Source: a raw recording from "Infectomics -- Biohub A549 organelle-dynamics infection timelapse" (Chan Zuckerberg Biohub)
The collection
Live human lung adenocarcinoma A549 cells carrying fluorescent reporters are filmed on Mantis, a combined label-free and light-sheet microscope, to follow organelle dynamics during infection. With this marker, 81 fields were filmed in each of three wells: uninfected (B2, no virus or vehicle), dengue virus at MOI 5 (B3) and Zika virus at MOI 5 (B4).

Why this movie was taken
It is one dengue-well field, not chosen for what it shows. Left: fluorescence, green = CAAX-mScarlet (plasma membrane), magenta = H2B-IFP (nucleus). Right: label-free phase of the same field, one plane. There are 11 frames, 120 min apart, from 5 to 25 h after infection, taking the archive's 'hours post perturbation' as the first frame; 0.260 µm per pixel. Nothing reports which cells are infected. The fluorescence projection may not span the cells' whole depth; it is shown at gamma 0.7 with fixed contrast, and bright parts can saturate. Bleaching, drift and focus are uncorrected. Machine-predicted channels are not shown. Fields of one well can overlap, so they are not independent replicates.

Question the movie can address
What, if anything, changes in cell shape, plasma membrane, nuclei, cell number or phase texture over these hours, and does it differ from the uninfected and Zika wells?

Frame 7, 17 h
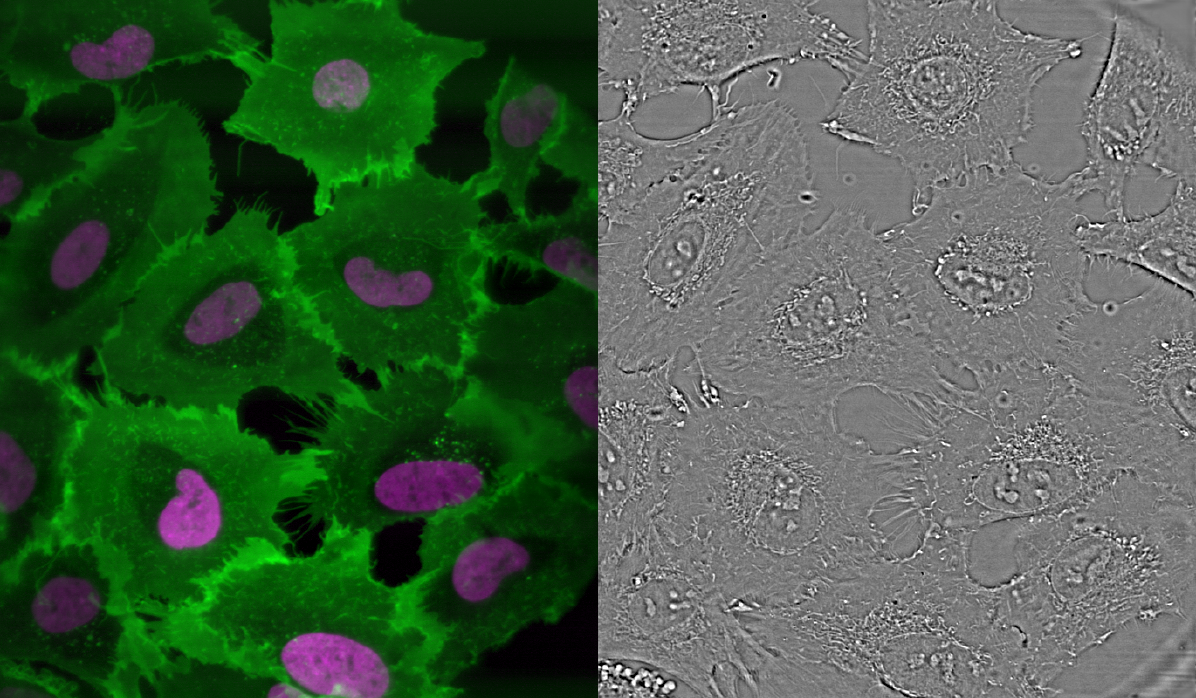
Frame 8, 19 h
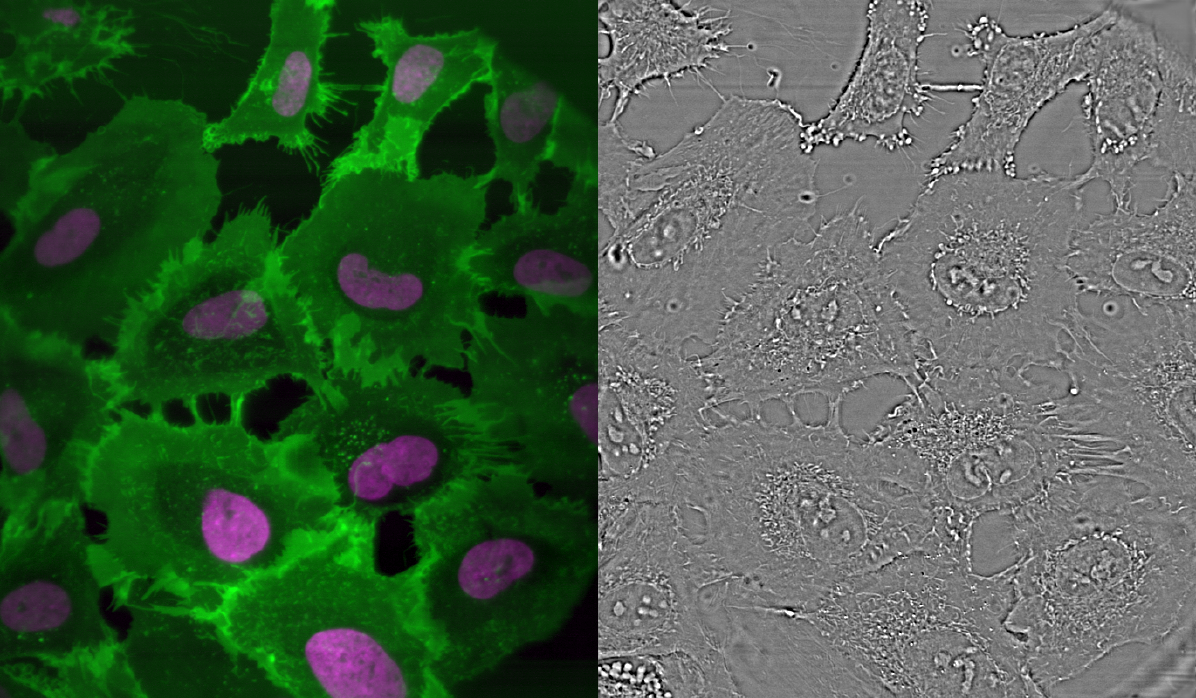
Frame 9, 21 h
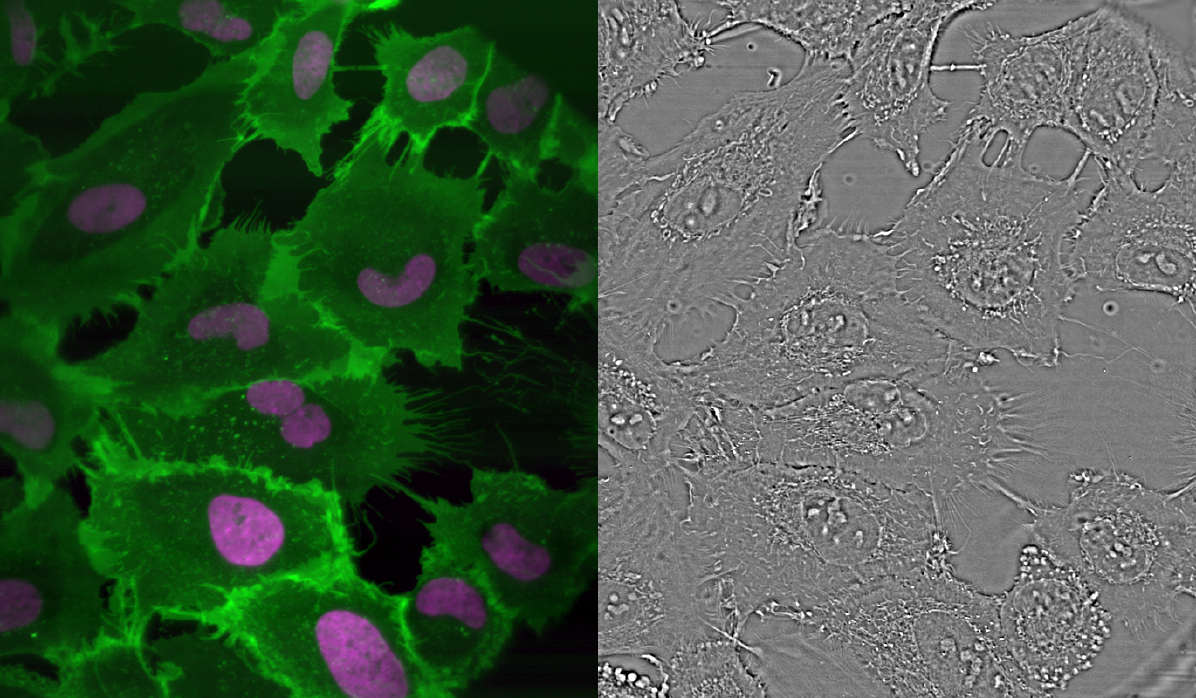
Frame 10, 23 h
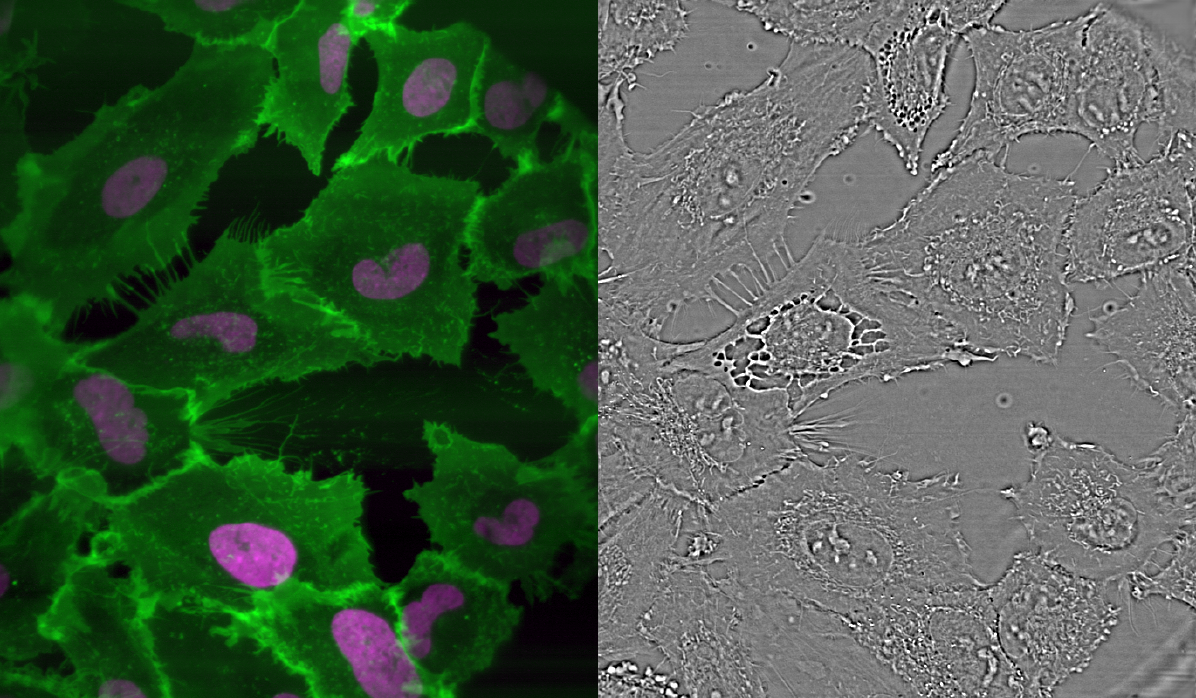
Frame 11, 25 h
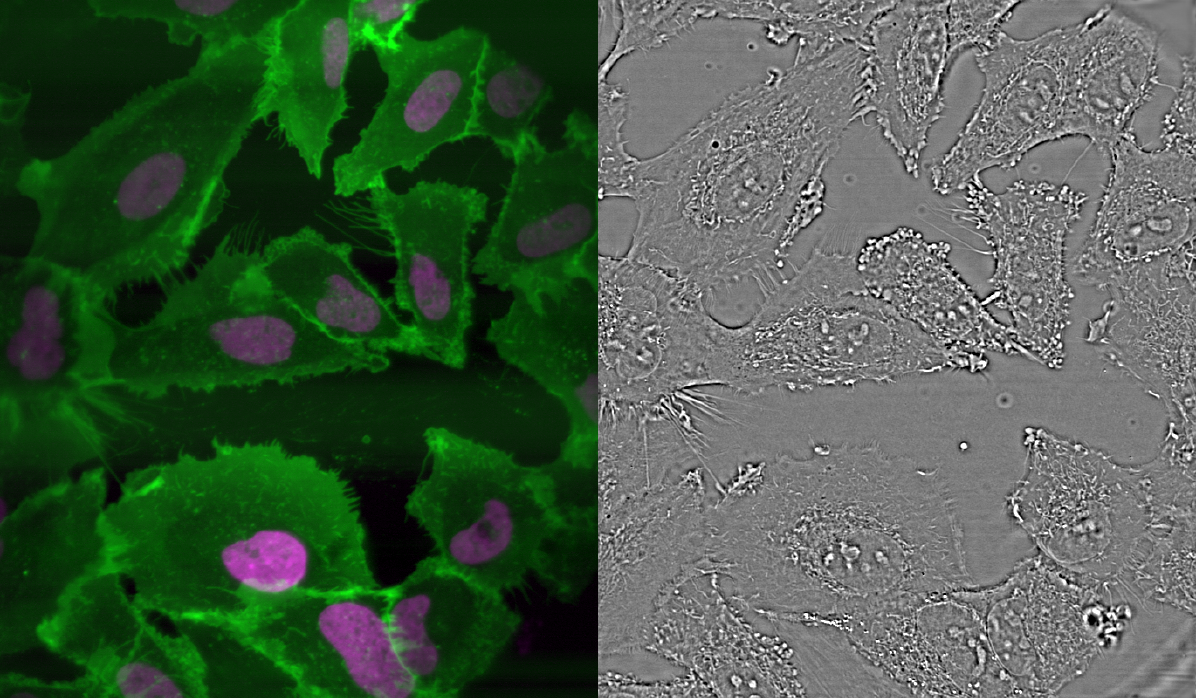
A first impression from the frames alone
Two separated spread cells fill with honeycomb vacuoles and clear them within four hours. Seen: neither cell has large compartments at 21 h. Both have them in phase at 23 h, packed around the nucleus in the left neighbour, and neither does at 25 h. Both stay spread with intact nuclei. Known: Zika can drive ER-derived vacuolation that ends in paraptosis-like death, which this recovery does not resemble. Inference: a transient swelling of ER, endolysosomes or macropinosomes. The near-synchrony in non-adjacent cells suggests either a shared trigger (osmolarity, medium, temperature) or a common infection stage. Similar compartments in other virus-well fields, but not in three uninfected ones, make an infection link plausible and unproven.

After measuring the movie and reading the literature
Two dengue-well cells briefly show honeycomb vacuoles
In a dengue-treated dish, two spread lung cells looked packed with bubble-like compartments in one snapshot but not two hours before or after, and both stayed attached with intact nuclei; what the compartments are, and whether the virus caused them, is untested.

What is missing comes first: no neighbouring phase planes, no organelle or infection marker, two-hour intervals, and six movies out of 81 fields per well. The cause and the compartment are therefore untested.

What is seen is simple. Two separated spread cells in this dengue-well field have no large compartments at 21 h, are packed with sharp bright-walled dark chambers around or beside the nucleus at 23 h, and look ordinary at 25 h. In the left neighbour dark compartments run 9, 7, 42, 11 over frames 8-11 and their area 12, 9, 101, 18 µm2. The upper daughter is equally visible, but its count stays flat (20, 20, 22, 21), probably because cell edges fall in the window, so it rests on inspection. The left nucleus is indented from 21 h, smallest at 23 h and back to its earlier area at 25 h.

Across six movies I found four clear honeycomb cells. Two, both here, return to normal texture. One, in a second dengue field, fills at 25 h, the last frame (compartments 18 then 55). One multinucleated Zika-well cell is vacuolated at 23 h and has rounded with chambers remaining at 25 h, although its count hardly changes. Clear cells occur in 3 of 4 virus fields and 0 of 2 controls, but one control crop cut by the image edge is ambiguous, controls are denser and there is one well per condition. That does not establish an infection link.

Near-synchrony is mixed: three of four cells are first seen at 23 h, one at 25 h, while most neighbours look normal. I favour events of individual cells over a plate-wide change, without excluding the latter.

Could the data format produce it? The projection affects only fluorescence, where chambers are slightly darker than their rims with no clear bright lining; it could hide a lining. Phase is one plane, so chambers could have left it, although nuclei and granules stay sharp. Two-hour sampling means the true duration is only bounded below 4 h.

The nearest opened paper is PMC11581322: transient, survivable endolysosomal vacuolation with BK polyomavirus. Osmotic vacuoles in A549 are in PMC9655878, and Zika ER vacuolation with paraptosis-like death is reviewed in PMC6971992. Six topical searches found no report of brief, recovered vacuolation in dengue-exposed cells; Monel et al. was not opened. What remains new is small: two cells.

Deciding test: blind scoring of all fields and adjacent planes, then minute-scale imaging with ER, LAMP1, dextran and viral-antigen markers.

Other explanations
1) Shared clock-time trigger (osmolarity, medium, temperature): for, three of four clear cells, in two wells, are first seen at 23 h; against, B3_004005 begins at 25 h, most neighbours look normal and median nuclear area shows no common jump across movies, although it varies with few nuclei. About 20%. 2) Plasma-membrane-derived vacuole-like dilations: for, rapid and known in A549, and the left nucleus and cell change shape; against, no clear bright CAAX lining, but the projection may miss it. About 20%. 3) Zika-type ER vacuolation leading to paraptosis-like death: the look fits; survival of 2 of 2 main cells to 25 h does not, though later death is unobserved. The Zika multinucleated cell rounds while vacuolated and fits better. About 15% for the main cells. 4) Uptake or signals from dying neighbours: dying cells occur in the B3_004005 field; contact was not measured for the main cells. About 10%. 5) Imaging stress or a spontaneous event unrelated to virus: two controls cannot exclude it. About 30%. 6) Plane artefact: chambers may lie outside the phase plane at 21 or 25 h. Nuclei and granules of the same cells stay sharp, but other planes were unavailable. About 15%. Rivals overlap and do not sum to one.

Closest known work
Nearest opened: PMC11581322 (passages): BK polyomavirus gives transient endo-lysosomal vacuolation in a fraction of kidney cells without gross damage. Same: transient, subset of cells, survival. Differs: other virus and cell, entry-driven, from about 3 h, lasting many hours; vacuole identity established there. PMC9655878 (passages): plasma-membrane-derived vacuole-like dilations in A549 and other cells during osmotic recovery. Same: cell line, dark crowding vacuoles. Differs: imposed shift, minutes, no flavivirus. PMC11599563 (passages): LAMP-1-positive vacuoles from hypotonic or ion-depleted medium, reversible. Differs: imposed and slow. PMC6971992 (passages): review citing Monel et al. 2017 for Zika ER-derived vacuoles and paraptosis-like death; Monel itself not opened. PMC7508361 (passages): Zika vacuolation in myoblasts; no recovery in the passages read. PMC8121593 (abstract only): vacuoles in monocytic phagocytes exposed to dengue. Left as new: only that 2 cells in a dengue well show brief loss of a honeycomb texture.

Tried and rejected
Against or uninformative: a dark-spot count per frame did not isolate honeycomb cells. A windowed score ranked dying, rounded and blebbing cells above honeycomb ones, including control B2_007005, so it only proposed crops. Its 310 candidates from six movies were shown shuffled; not fully blind, since the movies had already been seen. Clear picks were 39, 109, 133, 274, 16, 110 and 174; unblinded, B3_004005, the main left neighbour and the Zika cell. Control crop 134 (B2_007002, 25 h, at the image edge) has bright walls and stays ambiguous; control crop 126 (B2_007002, 19 h) has a few dark spots beside a ridge; control crops 29, 65 and 184 look like blurred or dying material. The candidates did not return the upper daughter as a centred crop at 23 h, so the screen misses small honeycombs and control absence leans on direct viewing. The compartment count failed for the upper daughter, and in the Zika cell it changes little (33, 31, 39, 38; area 57, 52, 102, 85 µm2). The B3_004005 cell gives 12, 21, 18, 55. CAAX contrast in the upper daughter (-10.2) is confounded by nearby edges. Strict enclosed-hole segmentation failed on visible cases. Two folders could not be viewed before opening; B3_004005 was then opened, and control B2_001003 was left unopened.

